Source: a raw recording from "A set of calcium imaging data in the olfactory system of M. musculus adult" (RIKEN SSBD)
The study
In vivo two-photon GCaMP imaging of sensory neuron cell bodies, their axon terminals in glomeruli, and mitral/tufted cells, comparing activity during nasal airflow and during odors at several dilutions. Most recordings are narrow strips scanned at about 28 Hz to follow single sniff cycles.

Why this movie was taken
It is one trial of a concentration series that also includes octylamine, other dilutions and blanks. A living, tracheotomized adult mouse receives 'Pna' (probably phenethylamine) at 1:300; name and dilution are inferred from the file label. The indicator is GCaMP3 in mitral/tufted cells (dendrites in glomeruli, inferred). Artificial sniffing runs at one cycle per 0.6 s (inferred). Stimulus times are not recorded; onset near 55 s is inferred from sampled trials of this series, and the offset is unknown. Both panels show the same 509 x 24 µm strip. Top: fluorescence (gray). Bottom: dF/F against the 48-53 s mean; black no change, red +30%, yellow +80%, white +150% or more, blue -25%, cyan -50%. The 207 frames, each the mean of 3 scans, are 0.106 s apart and cover 48.0-69.8 s of a 73 s recording. Motion and bleaching are uncorrected; detector offset is not subtracted.

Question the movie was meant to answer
Does fluorescence in this strip change around odor presentation or with the sniff cycle, and if so where, when and in which direction?

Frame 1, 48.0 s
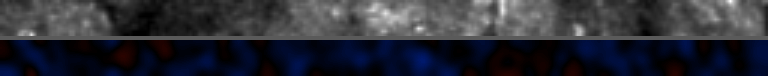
Mitral and tufted cells, the output neurons of the olfactory bulb, each send an apical dendrite into a glomerulus, where it branches into a tuft among the axon terminals of sensory neurons expressing one odorant receptor. Glutamate from those terminals depolarizes the tuft, and calcium entering through receptors and voltage-gated channels brightens GCaMP3, while periglomerular and other interneurons limit or suppress that drive. Airflow alone can also engage this circuit, because in other work many sensory neurons respond to mechanical stimulation as well as to odorants. Here the artificial sniff sets the rhythm, and the trial asks what an amine, probably phenethylamine, adds to it; such amines can activate trace amine-associated receptors, whose glomeruli cluster dorsally.

The tufts are at rest before odor. Finely mottled, brighter stretches are probably dendritic neuropil of several neighboring glomeruli. The dim stretches between them could be vessels, or glomeruli with little indicator or little resting calcium. Calcium across much of the strip, including its brightest central neuropil, sits slightly below the baseline average, with only small scattered spots above it. That could be a low phase of the sniff cycle, but one frame cannot separate this from photon noise or slight brain movement. No glomerulus stands out as activated.

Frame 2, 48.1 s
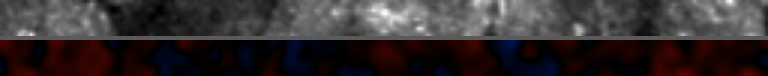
The tufts remain in their resting, pre-odor state, but calcium signal across most of the strip has moved from slightly below the baseline average to at or slightly above it within a tenth of a second. The neuropil at both ends now sits modestly above baseline and the bright central neuropil is back near its mean, while a few patches, including one beside the central neuropil, stay slightly low.

A shift shared by several probable glomeruli is harder to explain by independent photon noise alone. One possibility is the sniff: one-sixth of a cycle has passed, and GCaMP3 can rise within about that time, though its slower decay should blunt a 0.6 s rhythm. A small axial movement of the brain would also change many tufts together. Only a repeat at the sniff interval would favor airflow drive, and even that would not exclude movement locked to the cycle.

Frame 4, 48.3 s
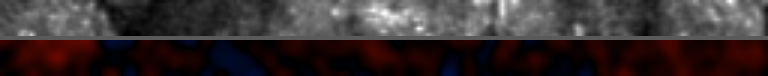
The tufts remain in their pre-odor state, with the small shared calcium rise holding rather than growing. Signal in the central neuropil and at the end beyond it, past the dim gap, strengthened about 0.1 s after the previous frame, then eased. The neuropil at the opposite end stays modestly above baseline, well short of a 30% rise. Low patches beside the central neuropil have largely returned to their mean, while a new one in the dim stretch probably reflects noise over a weak baseline.

Persistence over successive samples makes chance photon noise a weaker explanation for the broad rise. It fits a weak sniff-linked input, with calcium entering many tufts together and GCaMP3 releasing it slowly, since about half a cycle has passed since the first low frame. A slight focus shift could do the same, and no repeat has yet been seen. No single glomerulus stands out from its neighbors.

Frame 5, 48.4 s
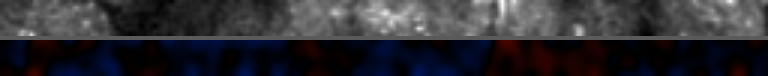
The small shared rise in the tufts did not last. Within about 0.1 s, signal in the neuropil at both ends and at the center fell back to or slightly below the baseline mean. The exception is the probable glomerular neuropil just beyond the center, on the near side of the dim gap, which stays modestly elevated, by about 3%.

The quick fall does not decide between calcium and movement. GCaMP3 can be slow to dim, but its transients in beating heart cells decayed in about 220 ms (PMC4630588), and the rise here is measured from a running mean, not from a calcium-free floor, so most of it can disappear within one sample if airflow drive pauses. Calcium entering and leaving the tufts in time with the sniff therefore remains possible, and so does a slight focus shift. The odd stretch beyond the center could be tufts driven at a later moment of the sniff, or uneven brain displacement. Only about two-thirds of a sniff has passed since the first low frame, so rhythm is still untested, and no odor response is present.

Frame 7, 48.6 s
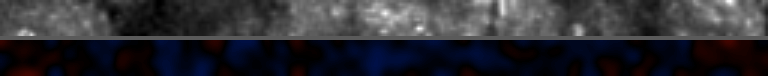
The tufts are still at rest, and the shared signal has dipped and partly recovered within about 0.2 s. At the low point most neuropil lay slightly below the baseline mean, the center most clearly. Now both ends are back at or modestly above their mean while the center stays slightly low. The stretch beyond the center that had stayed elevated shrank to a small spot and then returned to about its mean, so it gives little support for sustained local airflow drive.

This low comes roughly one sniff interval after the first, as weak rhythmic drive to many tufts would predict. However, one recurrence at flicker amplitude cannot establish a rhythm, and brain movement tied to the airflow would give the same timing. The quick rebound at the ends fits calcium entry or a focus shift, since GCaMP3 brightens faster than it dims. No glomerulus is distinctly activated or suppressed.

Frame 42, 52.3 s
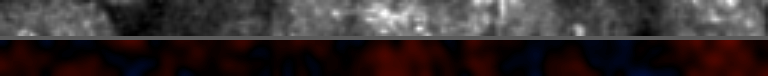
The resting state of the tufts has not changed over nearly four seconds of airflow: the same neuropil is bright, none has drifted lastingly from baseline, and no odor response has begun. The new evidence is rhythm. In the latest cycle, the center and both ends rose together by about 5%, fell below their mean within about 0.2 s, stayed low for about 0.3 s, and have now risen again. The interval between rises matches the 0.6 s sniff, so detection noise alone becomes a poor explanation.

Weak sensory input driven by airflow probably depolarizes many tufts together in this way. The swings are about 5% either side of the mean in the center and both ends, yet only 1-2% in comparably bright neuropil flanking the center, and the stretch just beyond the center rises about 0.2 s after its neighbors. Sideways displacement of the tissue stays below about 0.1 µm. A shared focus shift should not stop at such borders or arrive late in one stretch, so glomeruli differing in airflow sensitivity and sniff timing are the simpler reading, although uneven axial movement is not excluded. Odor is not needed for the rhythm: a blank trial of the same strip shows it at the same size.

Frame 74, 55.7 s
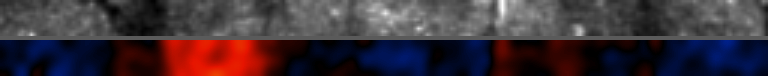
One glomerulus has switched on: its mitral and tufted cell tufts, at rest at 52.3 s and still near baseline at 55.1 s, began to rise at 55.2 s and had gained about 26% a tenth of a second later. The response fills about 70 µm with sharp borders, the size of a glomerulus, and the raw signal brightens too.

The timing fits odor onset near 55 s. Probably the amine opened receptors on sensory neurons converging here, and their glutamate depolarized the tufts. Calcium signal peaked near +30% around 55.4 s, fell by roughly half within 0.2 s, then rose again to about +28% at 55.7 s, as renewed drive at the next sniff would predict. The tissue hardly moved sideways, so the dip probably shows calcium clearing between sniffs, and movement cannot easily explain so local a rise.

The stretch just beyond the center has also risen, to about +6% at 55.5 s, and it holds near +4% at 55.7 s while its neighbors are low; a blank trial shows less, about +1 to +3%, so this is probably weak recruitment. The near end and center cycle around baseline as before. The far end barely rises with the first odor sniff, peaking just below its mean. Brief lateral inhibition could do that, but one sniff cannot establish it.

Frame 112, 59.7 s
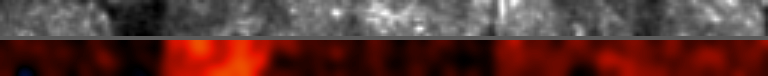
The responding glomerulus is still active more than four seconds after switching on, so its sensory input, and probably the odor, persists. Its peaks grew from about +30% to +53% over the first three sniffs, held there for two more, and have since slipped, as summed calcium followed by adaptation or presynaptic inhibition would predict. Its tufts ride each sniff on a raised floor: calcium signal bottoms near +27% at 59.2-59.3 s, climbs to roughly +45% by 59.5 s and is falling again by 59.7 s. Each sniff probably renews glutamate release before calcium has cleared and GCaMP3 has dimmed. The glomerulus was already rising at 59.4 s while the center remained low, and peaked about 0.1 s before the surrounding neuropil, so shared movement cannot be the cause of its rhythm.

Other glomeruli have joined weakly. Since about 56.0 s the far end, on both sides of the dim gap, has swung with each sniff to peaks of +12 to +22% and stayed above baseline even in the troughs, and the stretch just beyond the center holds +5 to +13%. In a blank trial of the same strip the far end instead sits slightly below baseline, which argues against focus drift and for odor-linked drive. The far end joined about two sniffs later than the strong glomerulus, so its input is probably weaker, or was held back at first by inhibition. The center still cycles around a mean only slightly above baseline, so lasting lateral suppression is not evident.

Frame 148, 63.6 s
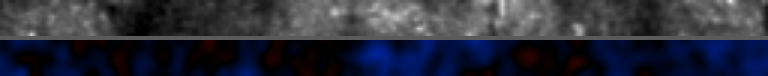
The odor response has ended in one glomerulus and set off a burst in its distant neighbors. The responding glomerulus made its last full peak at 60.7 s, reached only about +22% with the sniff at 61.3 s and was at baseline by 62.1 s, where it has stayed. Sensory glutamate release has probably ended because the odor left, letting calcium be cleared and GCaMP3 dim; adaptation or presynaptic inhibition could also contribute.

As it shut off, the far end of the strip fired up. Both of its stretches, on either side of the dim gap, rose from about +7% at 61.1 s to +37% at 61.4 s, twice their usual odor-period peak, then gave smaller rises at 62.0 and 62.6 s on the sniff rhythm and were near baseline by 62.9 s. This is an off response. The border with the stretch beyond the center is sharp, and a blank trial shows nothing at this time, so neither movement nor a valve puff explains it. Probably interneurons driven during odor had been holding these tufts back, and release from that inhibition let airflow or remaining odor drive them; in other work some glomerular-layer neurons respond at odor offset and some inhibited ones rebound (PMC3578271). Sensory neurons that themselves fire as odor leaves would look the same.

The sniff rhythm outlasts the odor elsewhere: the center and near end rose slightly at 63.1-63.2 s, then fell back, while the formerly active glomerulus varies by only about 1%. The far end now dips slightly below baseline, but it does so in the blank as well, so post-odor suppression is not shown.

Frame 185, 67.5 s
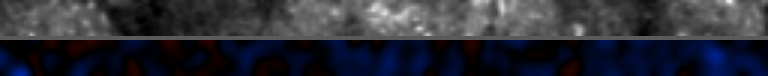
The tufts have settled back into their airflow-only state, and both the glomerulus that answered the odor and the far end that answered its offset remain off. The glomerulus stays within a few percent of its pre-odor mean, with no renewed activation. Only the side that had responded most sits about 5% low; the other phenethylamine trial examined, at 1:8100, leaves the same mark and a blank does not, so a slight after-suppression there is possible.

The weak sniff rhythm continues elsewhere. The center and both ends sink together at 67.0-67.2 s, recover to about their mean by 67.4 s, and are slipping again by 67.5 s. The stretch just beyond the center is again slightly high as its neighbors fall, as it was before odor. Such a repeatable mismatch could come from uneven movement locked to airflow, but other trials of this strip favor tufts with their own sniff timing: after strong octylamine responses, the near end loses its rhythm for a few sniffs while the far end keeps its own, which shared brain movement could not do.

The center has run low since the odor, by about 4% on average and by 10% in its deepest troughs near 66.5 s. The blank lacks this and the 1:8100 trial shows less of it, so inhibition, bleaching and a slow focus change all remain open. The far end is about 5% low in the blank as well, so its deficit says nothing about odor.

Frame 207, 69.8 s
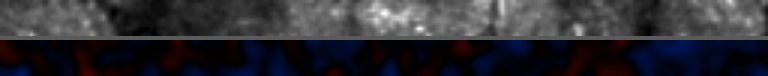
The tufts remain in their airflow-only state more than seven seconds after the odor-responsive glomerulus returned to baseline. Its calcium stays near the pre-odor mean with no rebound, and the far end has not repeated its burst. The other tufts complete one more weak sniff cycle: the center and both ends start near their mean at 69.2 s, sink together by 7-9% to a low at 69.5 s, and return by 69.8 s, one 0.6 s interval later.

The formerly active glomerulus barely joins this trough, and the stretch beyond the center again stays slightly high. Glomeruli differing in airflow sensitivity and sniff timing would produce this pattern. The nearly symmetric fall and recovery does not argue against calcium, because the odor-driven swings of the responding glomerulus had almost the same shape, rising in about 0.27 s and falling in 0.33 s. Some sniff-locked movement may still add to the swings.

The odor effects in this trial are therefore three: strong, reversible activation of one probable glomerulus, paced by the sniff; weak elevation beyond the center and at the far end while it lasted; and a brief burst at the far end as it ended. Lasting suppression elsewhere remains unsupported, since the center returns close to its mean.

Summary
Mitral and tufted cells receive glutamate from olfactory sensory neurons in glomeruli, and GCaMP3 in their tufts reports the resulting calcium. From 48.0 to 55.1 s airflow alone left the tufts near baseline, with fluctuations of about 5% at the 0.6 s sniff interval in the center and both ends.

At 55.2 s one probable glomerulus, about 70 µm wide and dim at rest, switched on. Its peaks grew over the first three sniffs from +30% to +53% near 56.6 s, then recurred about every 0.6 s on a raised floor, declining to +42% at 60.7 s. Each sniff probably renewed odor-driven glutamate release before calcium had cleared. From about 56.0 s the far end of the strip joined weakly, with sniff-paced peaks of +12 to +22%, and the stretch just beyond the center held +5 to +13%.

The strong glomerulus fell from about 61 s, with a small last rise at 61.3 s, and reached baseline by about 62 s. As it fell, the far end gave an off response, reaching +37% at 61.4 s with smaller rises at 62.0 and 62.6 s. Odor leaving after roughly six seconds fits both events. Release from inhibition could produce the burst.

From 62.9 to 69.8 s only weak sniff-interval fluctuations remained.

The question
Yes. Fluorescence increases strongly in one probable glomerulus from 55.2 s to about 62 s, with sniff swings riding on it. It increases weakly at the far end and beyond the center during odor, and at the far end again, briefly and more strongly, at odor offset. A blank trial of the same strip lacks all three, and the trial at 1:8100 repeats them, so movement, focus drift and valve switching are poor explanations. That the amine is phenethylamine rests on the file label.

Airflow alone probably drives calcium too. The weak rhythm is present in the blank, is small in some equally bright neuropil, and is delayed by about 0.2 s in one stretch. After strong octylamine responses the near end loses it for a few sniffs while the far end keeps it. Shared movement would not behave that way, though it may contribute. Lasting suppression is not established: the far end's later deficit also occurs in the blank.

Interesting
1. The far end answers the odor weakly but its offset strongly. Its tufts may be restrained by interneurons driven by other glomeruli, then released; in other work some glomerular-layer neurons fire at odor offset (PMC3578271). Sensory neurons excited as odor leaves would look the same. I am confident of the event, not of the cause. Imaging sensory terminals at the same sniffs, blocking GABA receptors, and varying odor duration would separate these.

2. The response builds over three sniffs and later declines slightly, and it is not smaller at 1:8100 (peak near +59%) than at 1:300 (+53%). High-affinity receptors near saturation, with adaptation or rising inhibition, could explain this; in other work nearly half of mitral/tufted glomeruli respond less once concentration passes an optimum (PMC11908152). The pattern is firm for these two trials, but real concentrations are unknown. A photoionization detector and repeated trials would test it.

3. The responding glomerulus shows only about 1-2% airflow rhythm before or after odor, yet follows sniffs strongly during it, while the center and ends do the reverse. Its sensory neurons may be weakly mechanosensitive, although its low resting fluorescence makes small changes harder to see. Confidence is moderate. Varying airflow pressure without odor, with a calcium-insensitive red reference, would test this.

4. Within the responding glomerulus, dF/F is stronger toward one side, and the same gradient returns at 1:8100, so it is not noise. It could reflect different tufts or uneven input, but uneven resting brightness could do the same. Volumetric imaging with sparsely labelled cells would decide.

